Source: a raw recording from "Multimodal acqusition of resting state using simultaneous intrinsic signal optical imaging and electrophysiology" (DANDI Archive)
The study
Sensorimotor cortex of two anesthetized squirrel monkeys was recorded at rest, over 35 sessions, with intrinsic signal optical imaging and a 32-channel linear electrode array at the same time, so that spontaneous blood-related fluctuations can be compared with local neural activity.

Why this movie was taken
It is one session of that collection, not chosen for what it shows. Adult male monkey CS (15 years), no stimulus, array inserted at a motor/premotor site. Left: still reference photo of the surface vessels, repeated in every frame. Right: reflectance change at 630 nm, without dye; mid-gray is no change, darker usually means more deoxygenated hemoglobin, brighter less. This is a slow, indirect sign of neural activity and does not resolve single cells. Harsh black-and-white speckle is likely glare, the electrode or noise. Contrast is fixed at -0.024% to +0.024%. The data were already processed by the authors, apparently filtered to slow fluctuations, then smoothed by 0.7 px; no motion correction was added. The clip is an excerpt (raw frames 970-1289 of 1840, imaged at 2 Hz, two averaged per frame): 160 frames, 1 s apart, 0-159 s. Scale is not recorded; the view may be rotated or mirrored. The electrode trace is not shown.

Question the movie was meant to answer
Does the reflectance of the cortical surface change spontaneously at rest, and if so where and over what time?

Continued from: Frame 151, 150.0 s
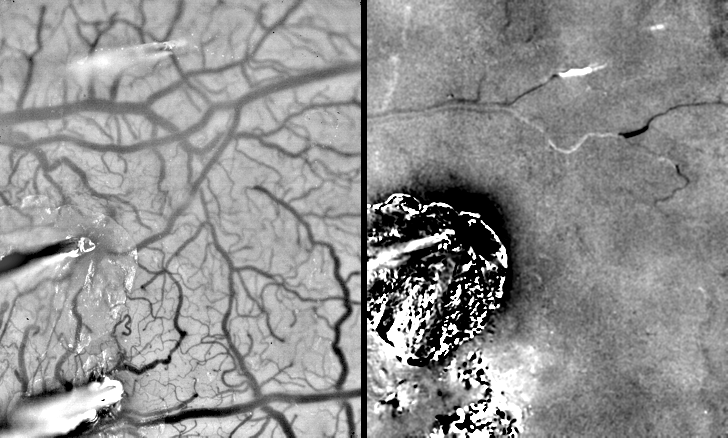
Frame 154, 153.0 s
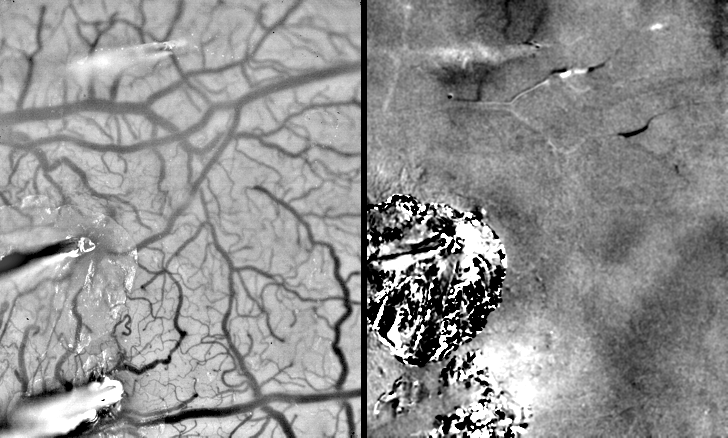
The cortex continues to lose deoxygenated blood below the array while tissue across the central vessel probably gains it. The bright parenchyma below the array strengthens and spreads toward the central vessel from 150 to 153 s. The rim around the array meanwhile goes from very dark to near baseline or brighter, so lighting there does not simply set the patch; washout by inflow gains some support. Between the central and winding vessels, darker tissue becomes distinct by 152 s and deepens by 153 s, leaving a paler strip. More oxygen use or blood volume could cause this. The winding vein shows no clear response.

The upper tree's reversal is already ending. The downstream branch clears from its outer part back to a dark origin, as at 139 s, and the lower branch fades. The side branch's inner part and feeding trunk turn from dark to thin bright lines with dark edges, which favours slight movement over wall tone. Tissue and fine vessels near the upper edge darken as the reflection brightens, so oxygenation there is uncertain.

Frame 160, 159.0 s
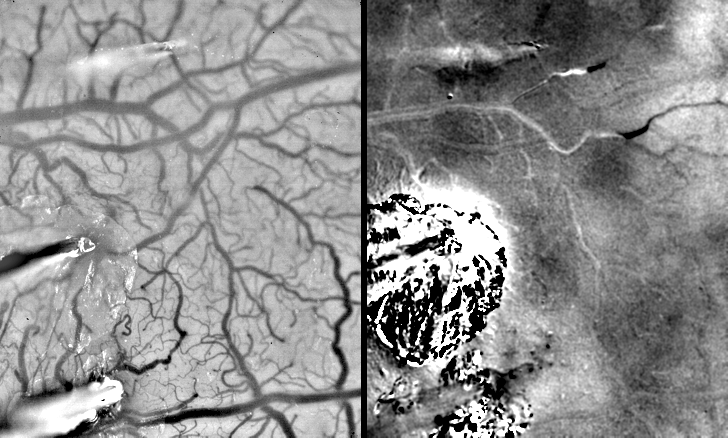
The cortex ends the clip with a network-wide vessel change and another hand-over of deoxygenated blood between territories. From 156 s the upper trunk, its lower branch and the central vessel's upper course brighten together, while the downstream branch stays dark and darkens farther out. Lower branch and downstream branch have been opposed through most of the clip, so neighbouring stretches of one vessel seem to hold opposite tone. If these are arteries, narrowing upstream could brighten them, but the array's rim brightens strongly just beforehand, so slight movement or lighting may contribute.

Below the array, washout subsides from 154 s, and the small dark venule darkens along its course by 157-159 s, probably as deoxygenated blood collects in it again. The dark territory beside the winding vein deepens to about 156 s, then fragments and weakens, without a clear vein response. A new dark focus forms just below the lower branch, away from the glare. Dark foci also return below the large trunk and, more weakly, beside the array, the pair seen near 20, 88 and 99 s, which hints at recurring local units.

Over the clip, resting cortex does change spontaneously, in patches lasting several seconds to over ten. Without the electrode trace, I cannot say whether neurons or vasomotion started them.

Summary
Cortical neurons and glia depend on arteries that dive into the tissue, capillaries that unload oxygen and veins that drain it. At 630 nm, local darkening is usually read as a lagging sign of raised activity through more deoxyhemoglobin (PMC10622145), though greater blood volume or slower flow can also produce it. In this resting, anesthetized cortex, tissue between the central vessel and winding vein darkened to 3-5 s and fragmented by 10 s, while the vein brightened, probably draining better-oxygenated blood. Veins darkened together at 23-28 s, suggesting a shared fall in inflow, and recovered by 32 s; the winding vein's lower course darkened again, more locally, at 40-48 s. Later changes moved between territories: below the array (50-61 s, 68-79 s, 121-137 s), along the central vessel (58-64 s, 86-93 s), and beside the winding vein, which was dark at 64-70 s, bright at 145-149 s and dark again at 153-158 s. Tissue below the large trunk and tissue beside the array darkened as a pair near 20, 88 and 99 s, and weakly at 159 s. Most tissue was near baseline around 40 and 121 s. The upper vessel tree repeatedly reversed contrast, branch by branch. At 159 s its trunks brightened together as array glare surged, so that last change is least secure.

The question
Partly. Reflectance does change without a stimulus, by roughly 0.005-0.015% in parenchyma. Tissue away from the glare gives the best evidence: beside the winding vein it is dark at 5 s, bright at 27 s, dark at 34 s, bright at 147 s and dark at 156 s. Dark patches typically last about 6-14 s at half depth; venous darkening at 23-28 s shows a broader event. The sharpest changes lie in the upper vessels, and tissue beside the array is compromised by glare. The timescale is not a free measurement: almost all the fluctuation lies between 0.01 and 0.1 Hz here, in two other sessions of this monkey and in another monkey, as expected if the authors' filtering sets it. The movie cannot show whether neural activity, vasomotion or systemic physiology drove the changes.

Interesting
First, tissue and vein were not coupled in a fixed way. Dark tissue with a bright vein (5 and 66 s) alternated with bright tissue and a dark vein (27 and 43 s) over the first 70 s, whereas near 130 s upper vein and tissue darkened together, and near 37 s the vein hardly responded. Inflow, volume and oxygen use may dominate in turn. Moderate confidence; multiwavelength imaging with flow measurement would separate them.

Second, the upper tree reversed in opposed segments: its lower branch and the upper downstream branch were opposite for most of the clip, with irregular swings of roughly 12-30 s. The upper downstream branch and the outer side branch changed mainly across the vessel's width and did not follow the field's slight common shift, which favours local wall tone or blood content; the lower downstream branch and trunk margins look more like movement. In anesthetized rats, vasomotion near 0.1 Hz is driven by the arterial tree (PMC12715225); these swings are slower. Moderate confidence that they are vascular, low confidence in the cause; measure diameter after motion registration, alongside pulse, breathing and blood pressure.

Third, two separate territories, below the large trunk and beside the array, rose and fell together in both halves of the clip (correlation about 0.8), more than their slow fluctuations would match by chance, and they tracked the array's rim only weakly. This suggests shared supply or linked neural populations. Moderate confidence in the pairing, low in its cause, because the pair was picked by eye in one clip and one focus lies near glare. Test with correlation maps over the full recording, compared with vascular anatomy and, near the array, with lagged electrode activity.

